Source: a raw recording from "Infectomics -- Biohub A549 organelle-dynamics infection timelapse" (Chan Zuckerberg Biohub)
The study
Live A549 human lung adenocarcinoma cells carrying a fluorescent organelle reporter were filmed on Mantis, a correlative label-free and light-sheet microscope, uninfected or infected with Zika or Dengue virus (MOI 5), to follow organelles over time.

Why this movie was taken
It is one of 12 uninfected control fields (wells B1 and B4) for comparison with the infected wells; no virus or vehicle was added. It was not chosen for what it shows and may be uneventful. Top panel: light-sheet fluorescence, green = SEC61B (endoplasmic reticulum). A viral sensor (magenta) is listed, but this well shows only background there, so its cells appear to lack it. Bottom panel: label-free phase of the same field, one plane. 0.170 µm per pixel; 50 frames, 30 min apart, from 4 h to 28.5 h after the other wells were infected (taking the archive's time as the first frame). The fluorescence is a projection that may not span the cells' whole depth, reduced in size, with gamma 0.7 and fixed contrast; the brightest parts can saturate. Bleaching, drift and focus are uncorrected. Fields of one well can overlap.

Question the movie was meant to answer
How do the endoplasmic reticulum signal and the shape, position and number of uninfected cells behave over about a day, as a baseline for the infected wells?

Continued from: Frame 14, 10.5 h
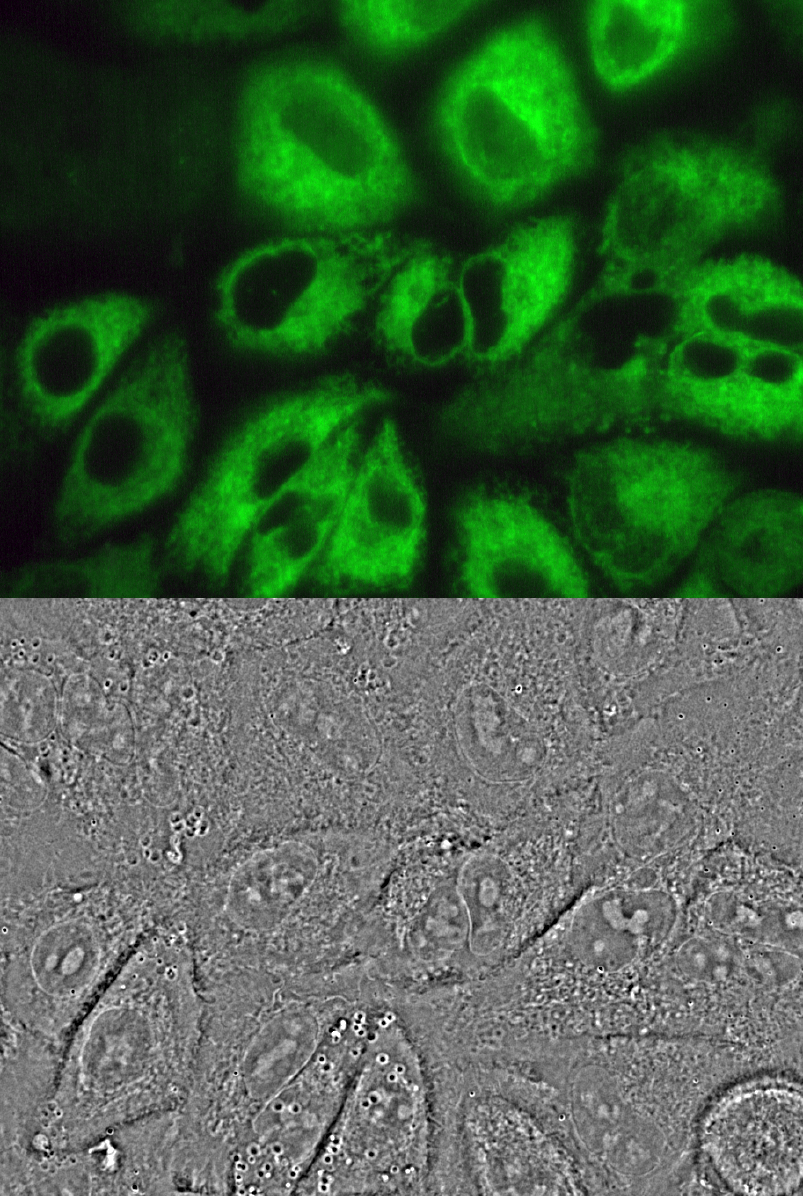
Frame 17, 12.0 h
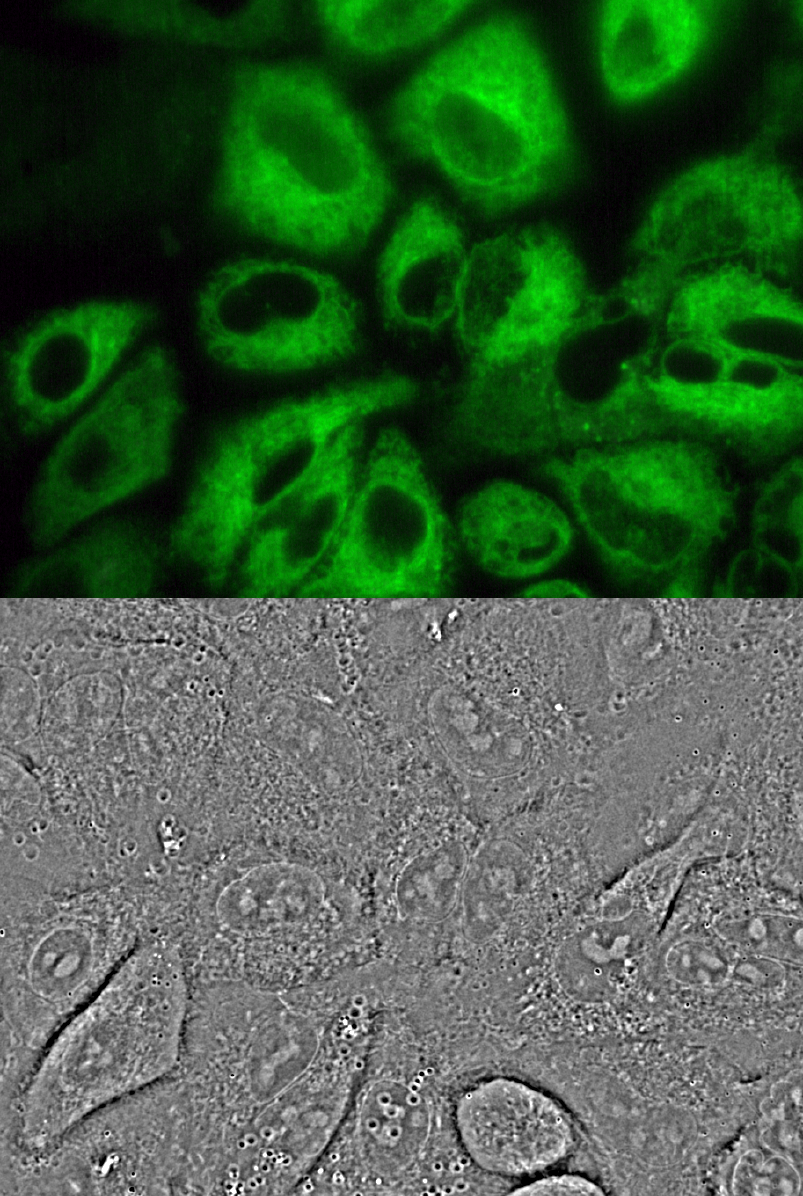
Two more cells appear to divide, which sustains proliferation in this uninfected field. The cell at the lower margin is still spread at 11.0 h and is a refractile sphere by 11.5 h. By 12.0 h a smaller round cell abuts another at the frame edge, probably its daughter pair. A narrow ER-free slit, set to one side of the fully visible cell's SEC61B-marked ER, fits compact chromatin in late mitosis, with ER beginning to enclose it. Anaphase and furrowing again fell between frames.

The sphere at the lower-right margin is replaced by 11.0 h by two smaller bodies, which later show ER-rimmed, nucleus-like compartments. This favours division, although both are cut off by the field edge.

The earlier daughters stay in contact, each with one nucleus. Their left neighbour withdraws its ER-filled extension and becomes compact, probably by actomyosin contraction. The ER mesh veiling the right daughter's nucleus at 12.0 h may only reflect the sampled height. No death is evident.

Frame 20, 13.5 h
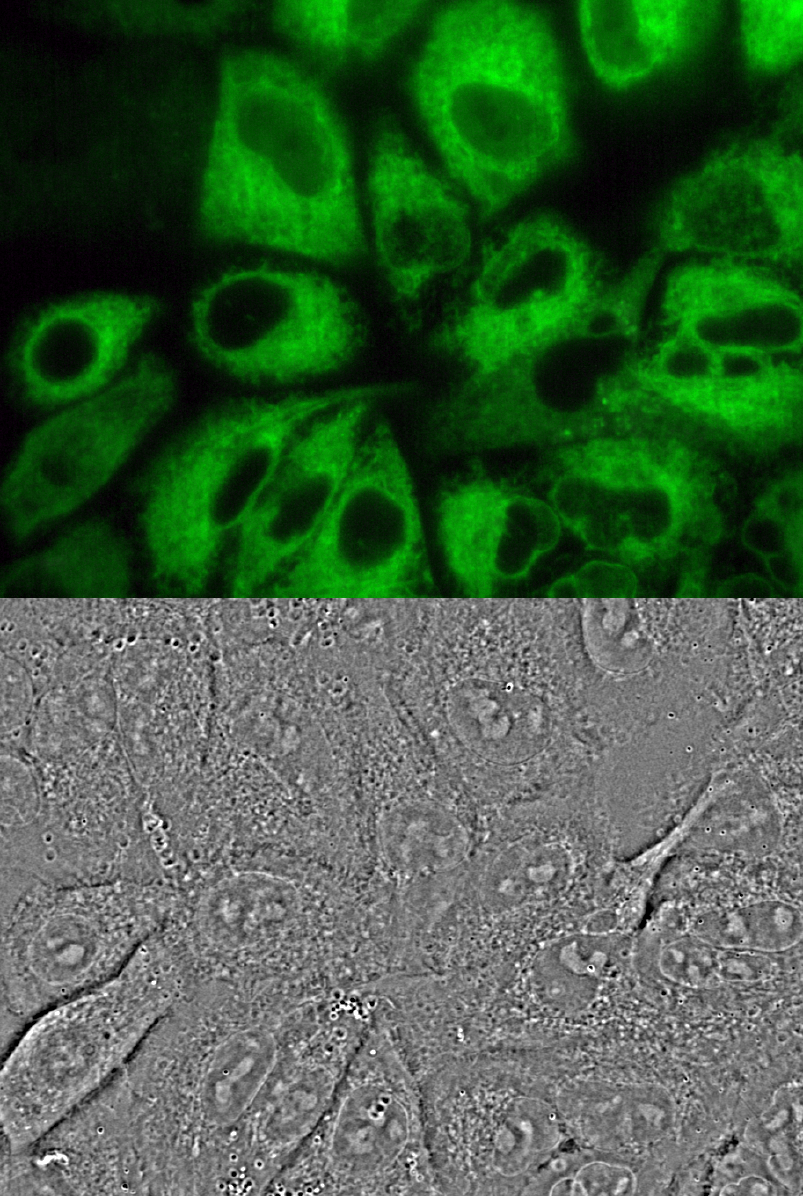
The newest daughter cells are leaving mitosis, which strengthens the reading of division at the lower margin. The more visible daughter flattens and loses its refractile edge by 12.5 h, and nucleoli-like bodies appear. By 13.0 h a thin SEC61B-marked rim encloses a much fuller nucleus, consistent with envelope reassembly, chromatin decondensation and import-driven swelling. The nucleus, notched by 13.5 h, stays at one side with most ER massed opposite, an asymmetry the first pair also showed. Its likely sister, at the field edge, has an ER-rimmed nucleus too.

The first pair's nuclei move apart and a wedge of ER-poor space opens between them by 13.0 h, as each daughter probably migrates away. Abscission is likely but not shown, since thin cytoplasm could still connect them. Their left neighbour shifts its nucleus toward one end, leaving ER massed at the other, and the ER-filled arm below it thins.

The uniform blur at 12.5 h is defocus, not ER loss. No death is evident.

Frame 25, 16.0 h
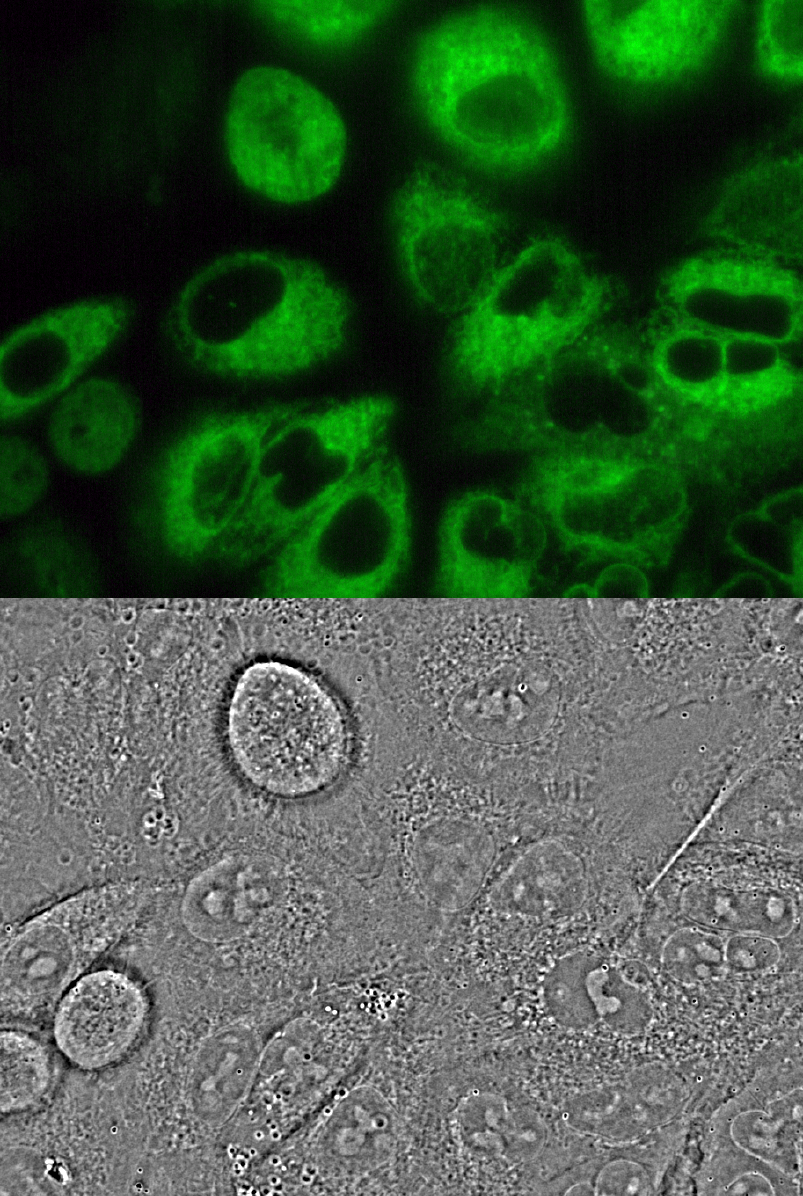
Proliferation continues: one more cell divides and another enters mitosis. The dim lower-left cell is spread at 15.0 h, a sphere at 15.5 h and two abutting round cells by 16.0 h. Spread mother to separate daughters within an hour matches the first division's tempo, and both daughters inherit dim SEC61B signal. The tall cell at upper left keeps its spread outline and nucleus through 15.5 h, then is a refractile sphere at 16.0 h with retraction fibres radiating from its edge. Its nuclear outline and nucleoli are gone, and SEC61B-marked ER surrounds only a faint, irregular ER-poor centre, which fits prometaphase or metaphase.

The first daughter pair close the wedge between them again, so their earlier separation was not lasting migration. In the middle cell of the lower trio, ER pushes into a deepening nuclear notch from 15.5 h, probably through crowding or cytoskeletal force. Near the right margin, a thick process thins to a taut strand, probably a stretched tail. No death is evident.

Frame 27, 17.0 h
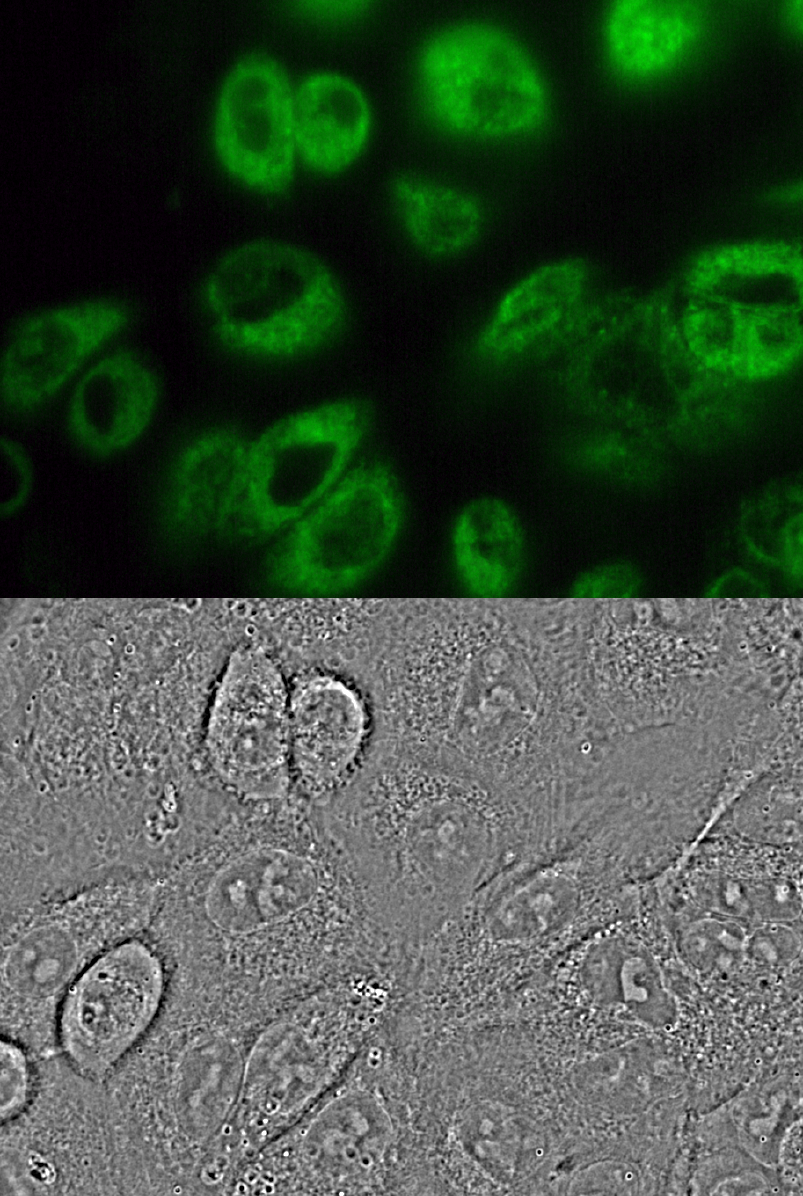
The mitotic cell at upper left completes its division and starts rebuilding its nuclei, confirming the 16.0 h reading. By 16.5 h two abutting daughters share its SEC61B-marked ER, and the smaller holds a narrow ER-poor slit roughly parallel to the shared boundary, as expected for a plate of segregated chromosomes. By 17.0 h both have fuller, rounder ER-free compartments, probably because envelopes reassemble and chromatin decondenses. The larger daughter elongates, but both remain steep-edged.

The dim lower-left daughter is about half an hour ahead: its small, partly divided nuclear space at 16.5 h becomes one ER-rimmed oval by 17.0 h, nucleolus-like bodies appear, and it stretches into a lens shape. Its sister keeps an ER rim at the field edge.

Other cells probably have not lost ER. The sampled level seems to have risen again, since thin margins vanish while phase shows spread cytoplasm and intact nuclei. The lower trio's lost nuclear notch is therefore uncertain. No death is evident.

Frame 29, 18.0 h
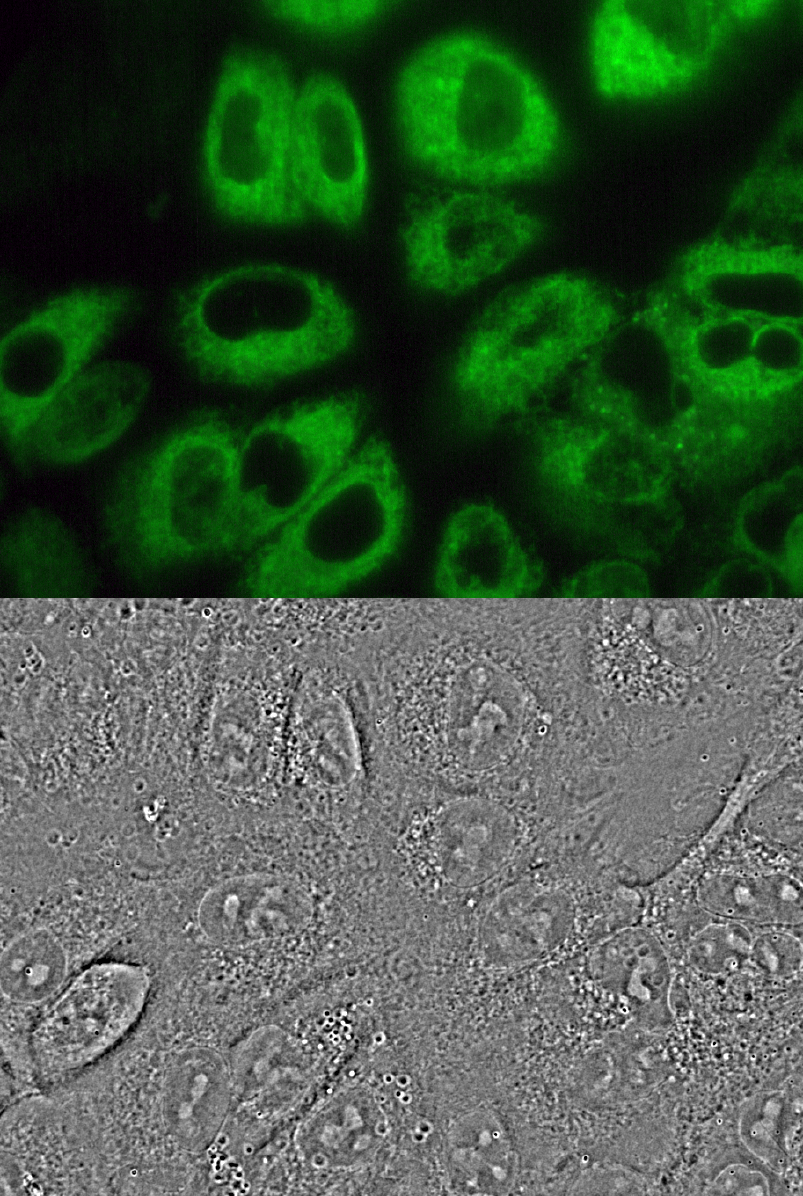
The upper-left daughters are re-entering interphase architecture. By 17.5 h both have flattened and elongated side by side, and nucleoli show in phase. The left nucleus, still infolded then, is a smoother ER-rimmed oval by 18.0 h, consistent with continued envelope expansion and import. Much of their SEC61B-marked ER now lies between the nuclei and at one end, so the far-side massing seen in the first pair is not a fixed pattern. The dim lower-left daughter is still steep-edged; its veiled nucleus probably sits above the now lower sampled level.

That lower level also explains the wider ER networks elsewhere. The lower trio's middle nucleus again carries an ER-filled notch, so its absence at 17.0 h was probably optical. The neighbour above develops a shallow dent against its densest ER, and a faint SEC61B speck inside the nucleus could be an envelope invagination.

The taut strand near the right margin broadens, so its thinning was reversible, probably as cytoplasm spreads along it. No new rounding or death is evident.

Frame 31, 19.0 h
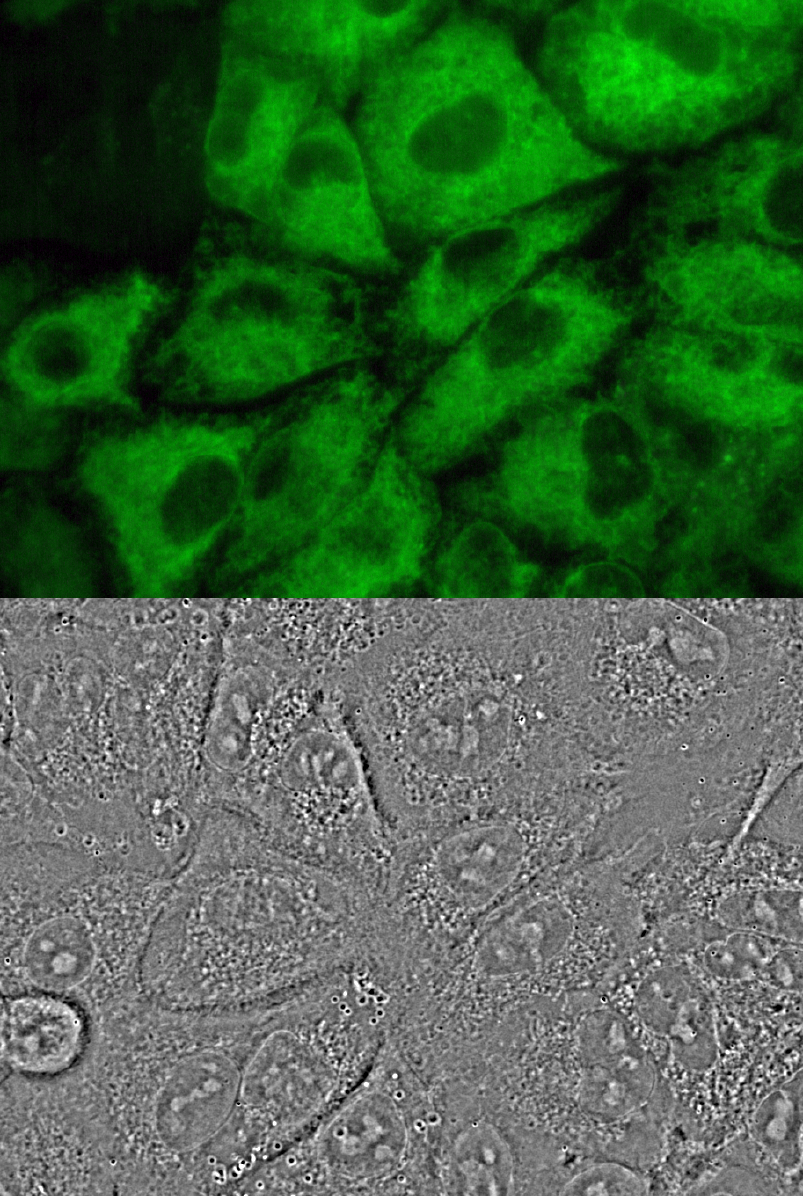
The level sampled by the light sheet has probably moved toward the cell bases. SEC61B-marked ER now fills broad footprints and reticular margins, while phase shows no matching surge of spreading. Much of the dark space between cells at 18.0 h was therefore probably thin cytoplasm. At 18.5 h, short ER-marked spurs enter two central nuclei from their rims, supporting envelope invaginations, though haze hides them by 19.0 h.

The upper-left daughters keep spreading and tapering, and their nuclei shift out of parallel as granular cytoplasm collects beside them. The dim lower-left daughter instead goes from lens-shaped to a compact, refractile sphere by 19.0 h. Only three hours after division, contraction or detachment is likelier than mitosis; early death is possible.

The cell to its upper right gains a steep outline while its nucleoli fade in phase, perhaps prophase, although a higher nucleus could look similar. The taut strand near the right margin lets go of its lower attachment and shortens, as a retracting tail would.

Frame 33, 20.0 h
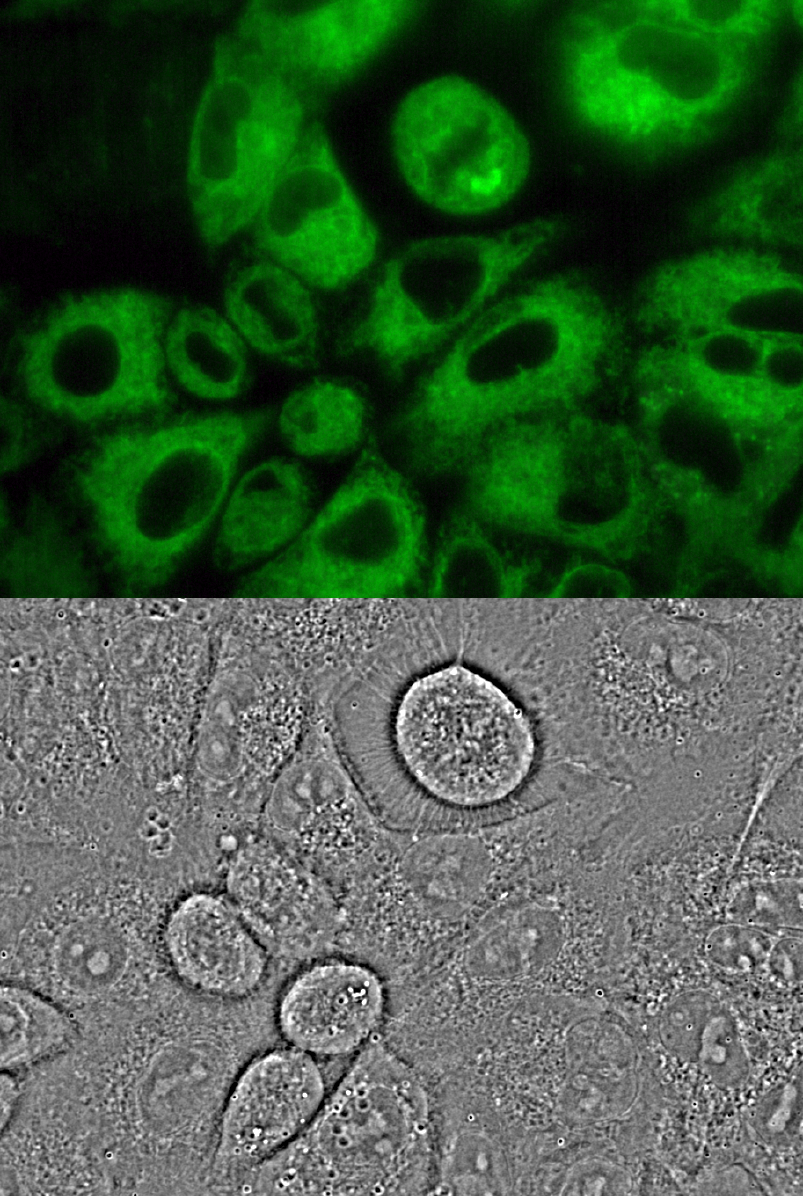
Mitosis now clusters: two neighbouring cells divide and a third enters within the hour. The steep-edged cell suspected of prophase at 19.0 h is a sphere by 19.5 h, as is the middle cell of the lower trio, each with coarse SEC61B-marked ER around irregular ER-poor spaces. By 20.0 h both have been replaced by daughter pairs. In the upper pair, ER surrounds narrow slits parallel to the shared boundary, fitting segregated chromosomes in telophase; one sister has already flattened while the other stays refractile. The lower pair's ER-poor spaces are smaller, perhaps because of tilt or height.

The large upper cell keeps its nucleus and nucleoli through 19.5 h, then rounds within its old footprint, held by radiating retraction fibres. An ER-poor band across its centre suggests metaphase; the bright ER patch beside it may be clustered membrane.

The dim lower-left daughter re-spreads and shows a nucleolus, so its contraction was reversible, not death. Narrower margins elsewhere probably reflect a higher sampled level. A spur still enters one central nucleus, supporting invagination.

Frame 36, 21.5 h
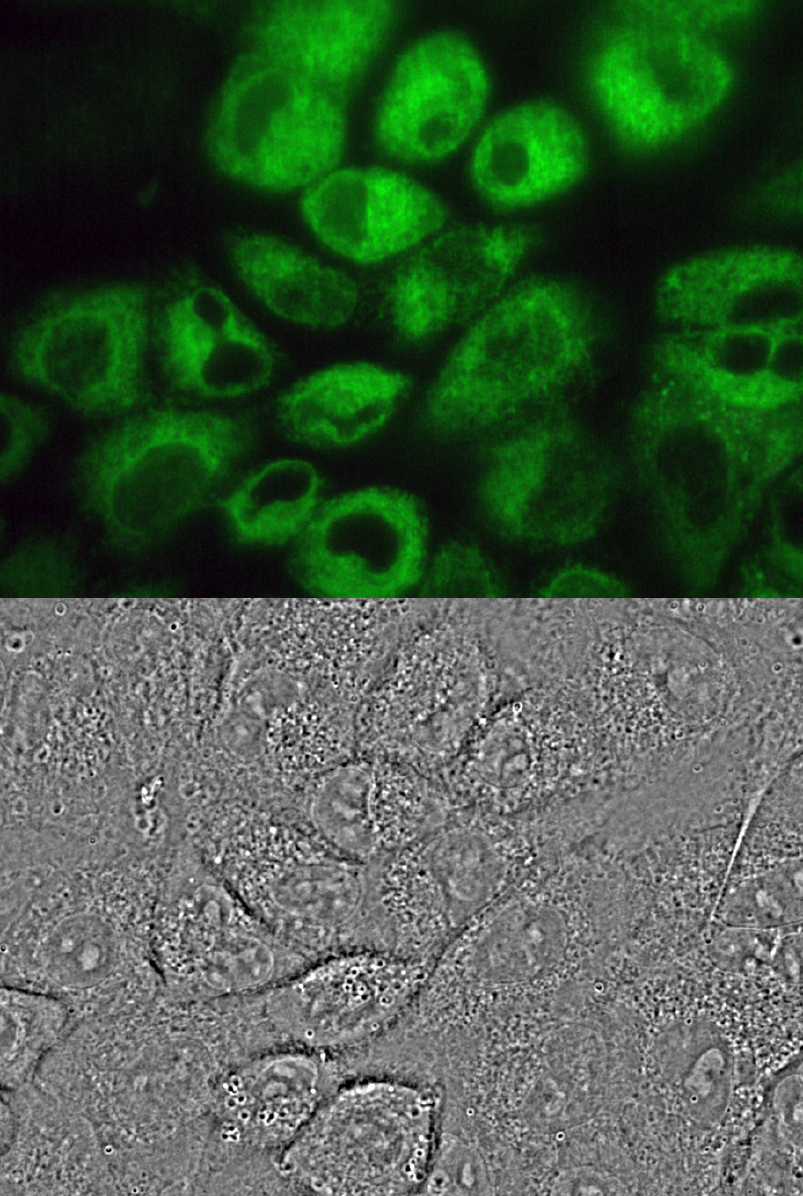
The third mitotic cell completes division, and all three new daughter pairs are rebuilding interphase nuclei. The large upper sphere becomes two unequal daughters by 20.5 h. By 21.0 h each has a small, rounded nucleus facing its sister, with SEC61B-marked ER massed on the far side, and by 21.5 h both have flattened.

Nuclear recovery differs between sisters. In the left-hand pair, one has a single oval nucleus, while the other keeps two ER-rimmed compartments from 20.5 h that enlarge instead of merging. A deeply lobed or ring-shaped nucleus cut by the light sheet could explain this, as could two nuclei after uneven segregation. In the lower pair, the upper daughter's nucleus emerges late and crumpled, with ER in its folds, while its sister's fills out.

The cell beside that pair retracts into a compact, steep-edged shape by 21.0 h, and by 21.5 h its nucleus turns from round to kidney-shaped. Its ER rim persists, which fits contraction, but nucleoli are hard to make out in phase, so early mitotic rounding is equally possible. A mesh now veils several central nuclei, probably because a higher level is sampled; phase shows them intact. No death is evident.

